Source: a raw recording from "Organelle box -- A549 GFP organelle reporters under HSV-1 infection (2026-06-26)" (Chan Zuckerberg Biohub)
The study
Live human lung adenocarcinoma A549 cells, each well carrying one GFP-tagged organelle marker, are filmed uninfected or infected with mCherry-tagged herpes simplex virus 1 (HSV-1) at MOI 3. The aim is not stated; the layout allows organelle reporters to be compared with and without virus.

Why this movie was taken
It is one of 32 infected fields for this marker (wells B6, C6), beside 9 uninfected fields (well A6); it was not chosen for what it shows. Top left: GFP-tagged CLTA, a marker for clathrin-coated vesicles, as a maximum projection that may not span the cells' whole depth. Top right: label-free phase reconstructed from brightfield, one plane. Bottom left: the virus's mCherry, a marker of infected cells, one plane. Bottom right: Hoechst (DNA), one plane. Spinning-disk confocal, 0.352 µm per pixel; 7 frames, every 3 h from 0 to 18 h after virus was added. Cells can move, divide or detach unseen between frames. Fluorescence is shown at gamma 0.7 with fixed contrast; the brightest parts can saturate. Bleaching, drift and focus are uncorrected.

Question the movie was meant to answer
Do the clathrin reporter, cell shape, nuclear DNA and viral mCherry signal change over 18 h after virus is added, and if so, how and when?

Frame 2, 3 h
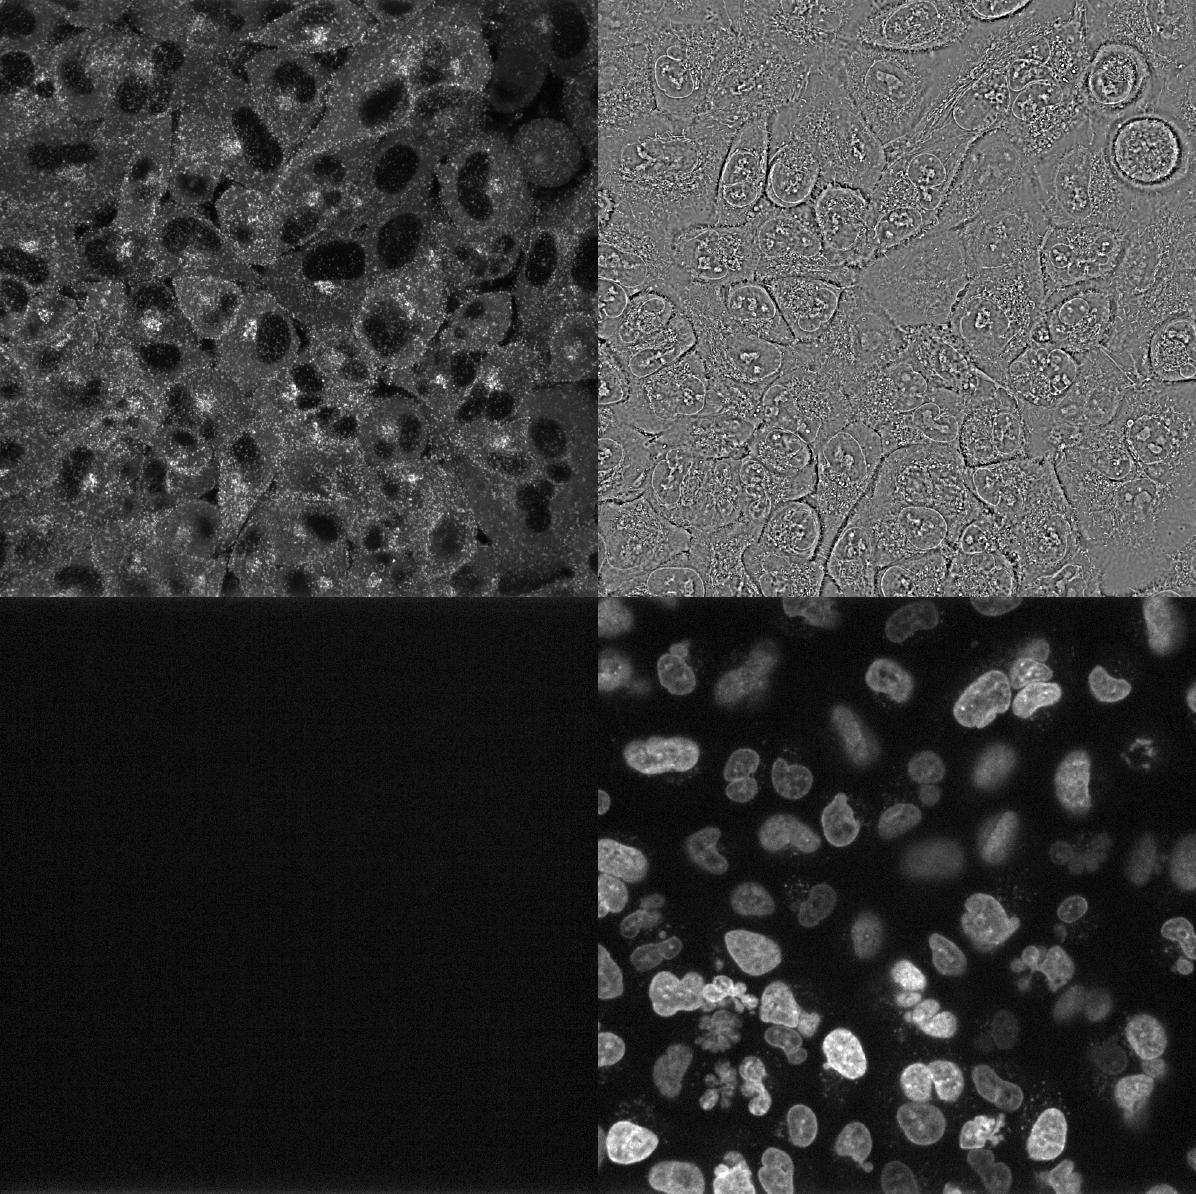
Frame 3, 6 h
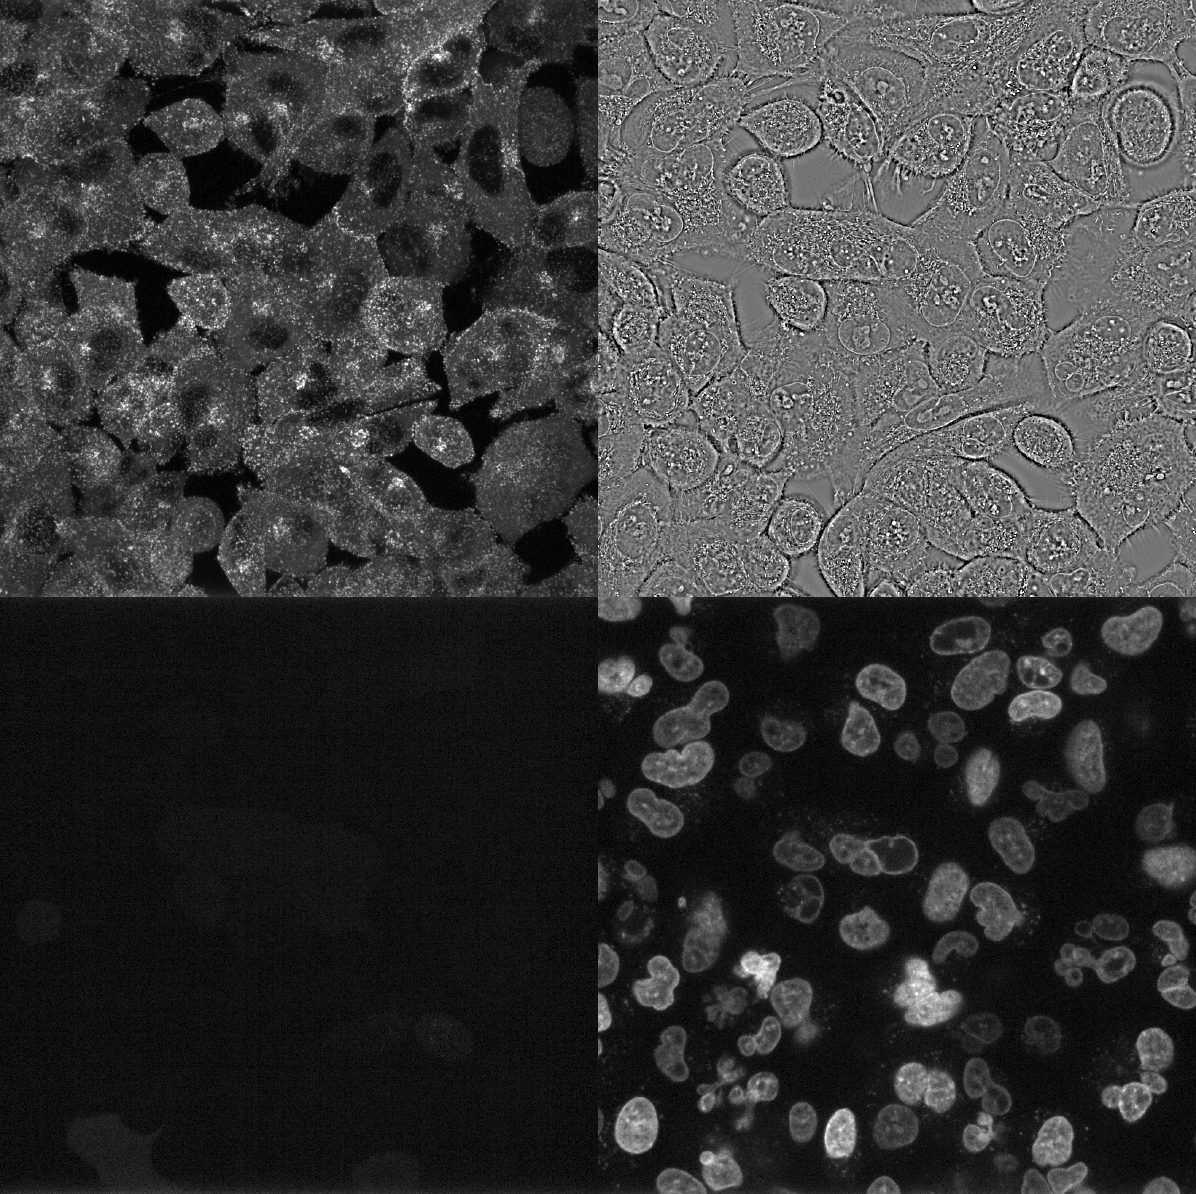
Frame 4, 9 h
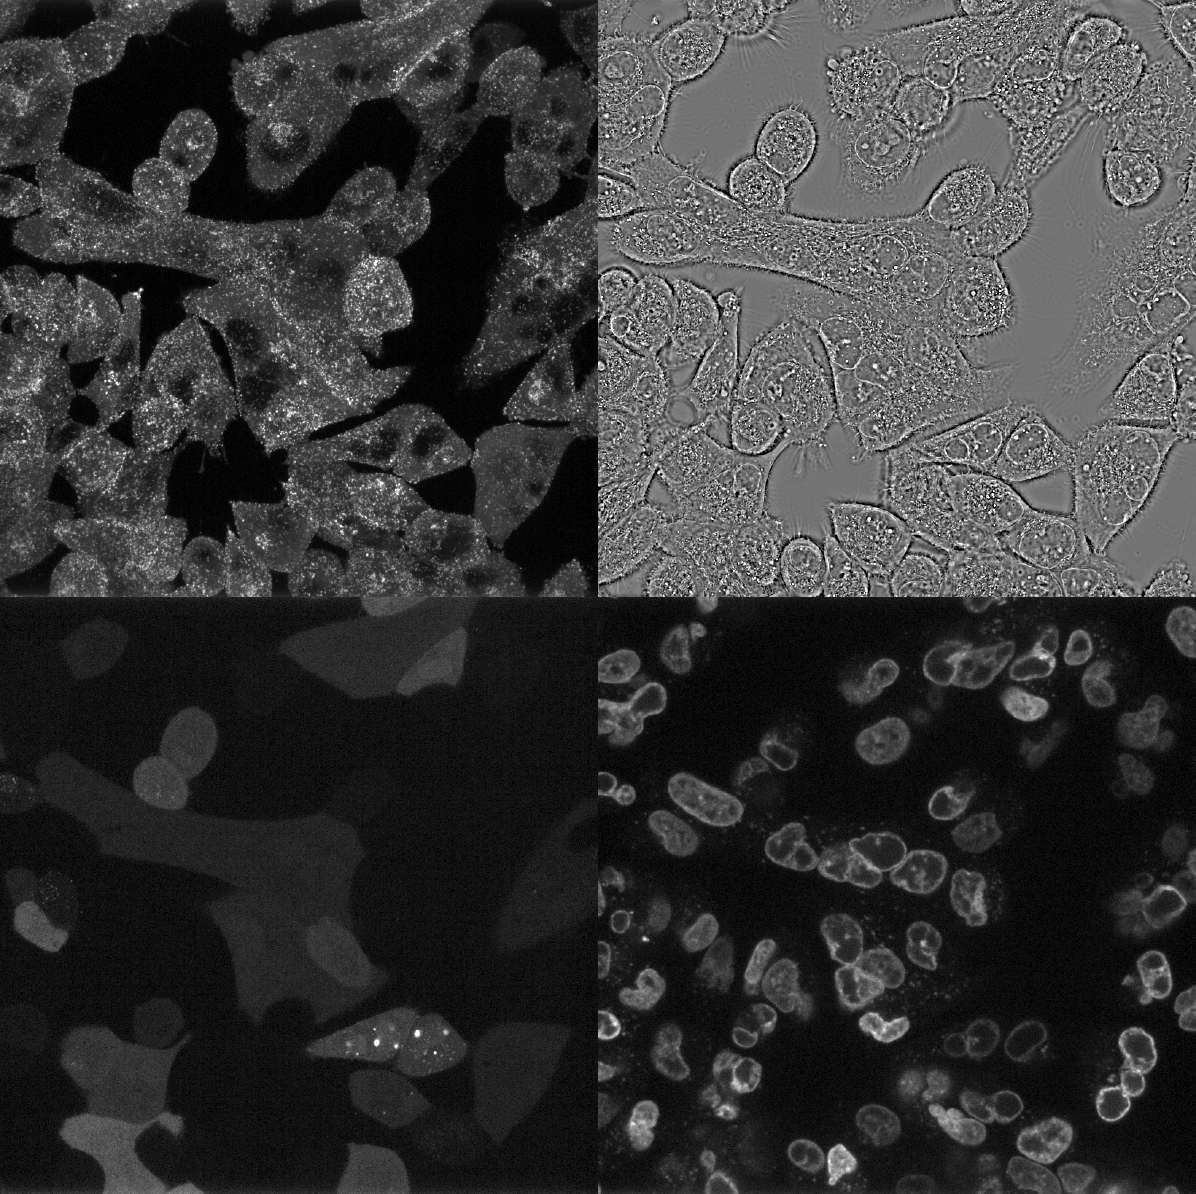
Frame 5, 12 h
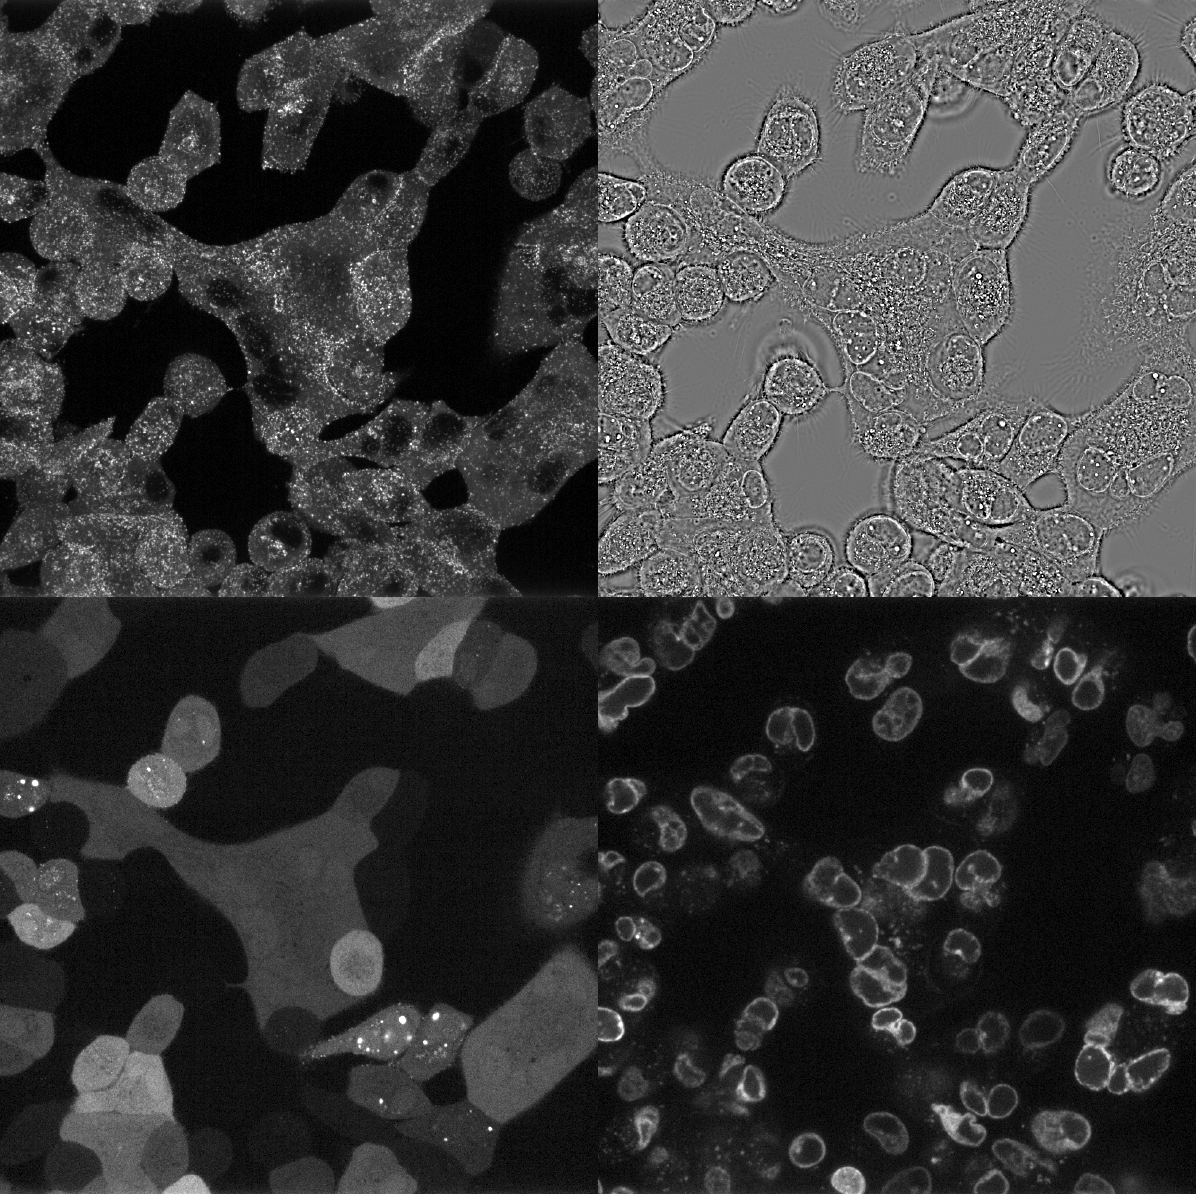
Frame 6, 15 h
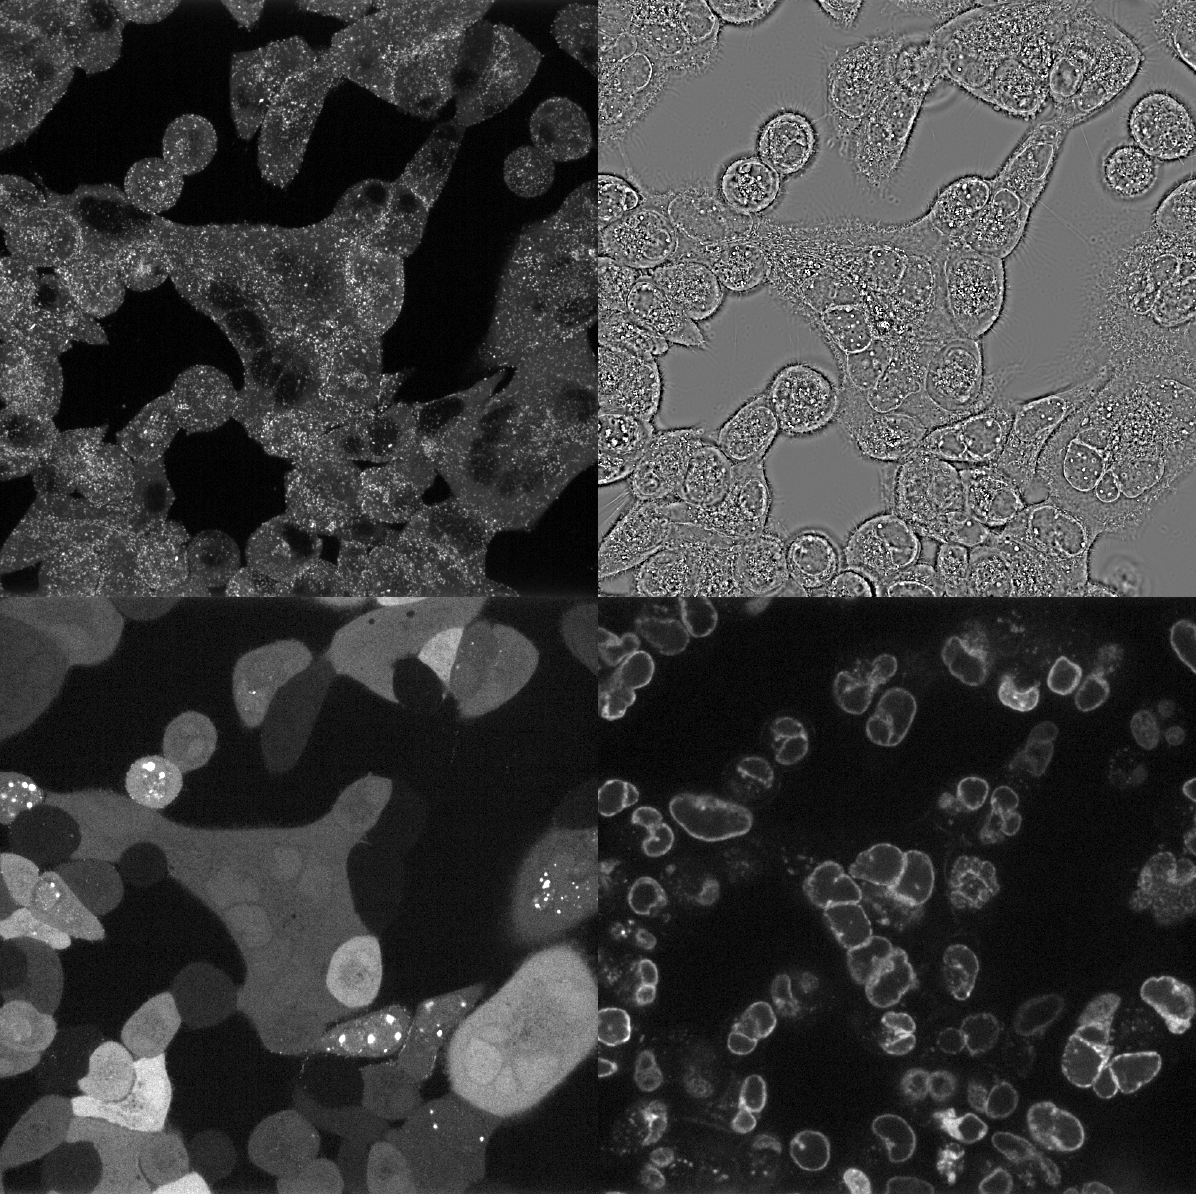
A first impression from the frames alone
Likely virus-induced fusion of an mCherry-positive cell with a dark cell that already has hollow nuclei. Seen: a clear gap divides the two cells at 9 h. At 12 h one continuous cell covers both places, with nearly even mCherry, both sets of hollow nuclei and no border in phase. Known: HSV-1 glycoproteins can drive fusion, usually strongly in syncytial strains or permissive cells. Inference: fusion fits better than overlap because mCherry is shared. The partner's hollow nuclei suggest that it was itself infected, so this may join two infections at different stages of reporter expression.

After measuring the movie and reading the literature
Herpesvirus-infected lung cells merge into one cell
Between 9 and 12 hours after herpesvirus was added, a lung cell glowing with the viral marker and a separate dark neighbour became one large cell with an even glow and several nuclei, most likely because the two cells fused.

Not testable here: no membrane label, z-stack, bleaching or fusion-defective virus is available, so fusion is inferred from shape, shared reporter and nuclei, and the virus as its cause is inferred from context.

At 9 h two A549 cells lie side by side. One has filled with viral mCherry and holds three hollow nuclear profiles; its triangular neighbour has almost none, and empty substrate separates them. By 12 h one body covers both places. mCherry that fell from 54 to background across the gap now runs at 158-228 without a step. Area is at least 1,830 µm², about 1.25 times the two cells together. A bilobed nucleus stays in the triangle's place with nearly unchanged Hoechst sum. The observation is confirmed for this 1 pair, with one correction: the triangle's nucleus was only partly hollow at 9 h.

How strong is the missing border? A check across the 12 h frame gave a mixed answer. At the junction the median mCherry gradient equals that of cell interiors, about nine times below that at known borders, and GFP texture is also interior-like. But the junction box includes some steep gradient, probably outer edge, and phase texture cannot tell borders from interiors at all. The first reader's 'no border in phase' therefore adds little.

Equal mCherry could be chance. Among 331 close nucleus pairs in four infected movies at 12 h, 37 were within 1.25-fold, same-cell pairs included. Accidental matching should thus be no more common than about 11%. The same count shows that most neighbours remain unequal: fusion here is selective or rare, not general. Total mCherry rose about 9.4-fold, so new synthesis, perhaps by both partners, contributed.

Similar events occur in 2 of 3 other infected movies, both from well B6: a measured pair in B_6_8 and a sheet seen by eye in B_6_4. C_6_6 showed none clearly. Neither of 2 uninfected movies showed a merger by eye, though A_6_7 contains a giant binucleate cell.

Overlap, or departure of the dark cell with spreading of the bright one, remains possible at about 11% together. Prior infection of the partner is likely from its changing nucleus and MOI 3, but infection brought by the fusion itself cannot be excluded at 3-h sampling.

No paper accompanies the record. HSV-1 syncytia are known and strain-dependent; the nearest opened paper, PMC10675736, scores them in fixed Vero cells. What is left is a timed, live A549 example: a new case of a known kind.

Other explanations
1. Overlap, the bright cell spreading over or under the dark one (about 6%). For: cells do overlap here and mCherry is one plane. Against: neighbouring overlaps leave mCherry steps; GFP, a projection, shows no border at the junction; the upper nucleus region is as bright as the body.
2. The dark cell left past the right edge and the bright cell flattened into its place, with nuclei coming into focus (about 5%). For: 3-h gap, image edge, unexplained dim nucleus. Against: similar bilobed nucleus in the triangle's place, area near the sum of the two cells.
3. The dark cell made its own mCherry and matched by chance with its membrane intact (about 3%). For: total mCherry rose about 9.4-fold while local means at five other places rose 1.9-3.2-fold, so redistribution alone cannot explain the brightness; chance matches are up to 11%. Against: no border in mCherry or GFP.
4. Fusion or failed division not caused by virus (about 1%). For: A_6_7 holds a giant binucleate cell and no virus mutant was tested. Against: no joining of gap-separated cells was seen in 2 control movies, by eye.

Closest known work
PMC10675736 (opened), nearest: HSV-1 HB94 strongly fuses cells into syncytia with gathered nuclei; HN19 gives only a small portion of membrane fusion. Same: HSV-1 syncytia. Differs: fixed Vero cells, MOI 0.01, 24 h; A549 is among its cell lines, but no A549 syncytium result was seen in the passages read. Left as new: a live A549 pair caught apart at 9 h and joined at 12 h, with unequal reporter before and even reporter after.
PMC5962101 (opened in part): fusion rarely occurs in HSV-1 infections; salubrinal induces syncytia in Vero cells infected with KOS or 17 (12-18 h). Differs: drug-induced, fixed.
PMC13556964 (opened in part): review; syncytial mutations lie mainly in gB, gD, gK, UL20, UL24; clinical isolates rarely form syncytia.
PMC8472851 (opened in part): review of gB/gK control of fusion.
PMC4810564 (opened in part): superinfection exclusion; cell fusion as a bypass was not found in the passages returned.
PMC2453120, PMC10892784 (abstracts only): hyperfusogenic HSV-1 strains.
The searches were limited to open-access titles and abstracts.

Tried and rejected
Early mCherry segmentations leaked into the spotted pair and were replaced by a cut segmentation. Drift of 5-11 px cannot remove a border. Phase texture was tried as a border test and failed: it does not separate known borders from interiors. The central multinucleate cell of the main movie looks like a syncytium, but its merging was not resolved and it was not counted. No total of fusion events per field was made.
Could processing have produced it? GFP is a maximum projection and could hide overlap; mCherry and Hoechst are single planes and could miss an overlapping cell or nucleus. Display gamma was inverted for measurements and the merged cell was not saturated at 12 h (mean 166.5 above background on a 1,000 scale). No frame averaging is stated in the record. None of this creates a new joined body, but overlap is not fully excluded.

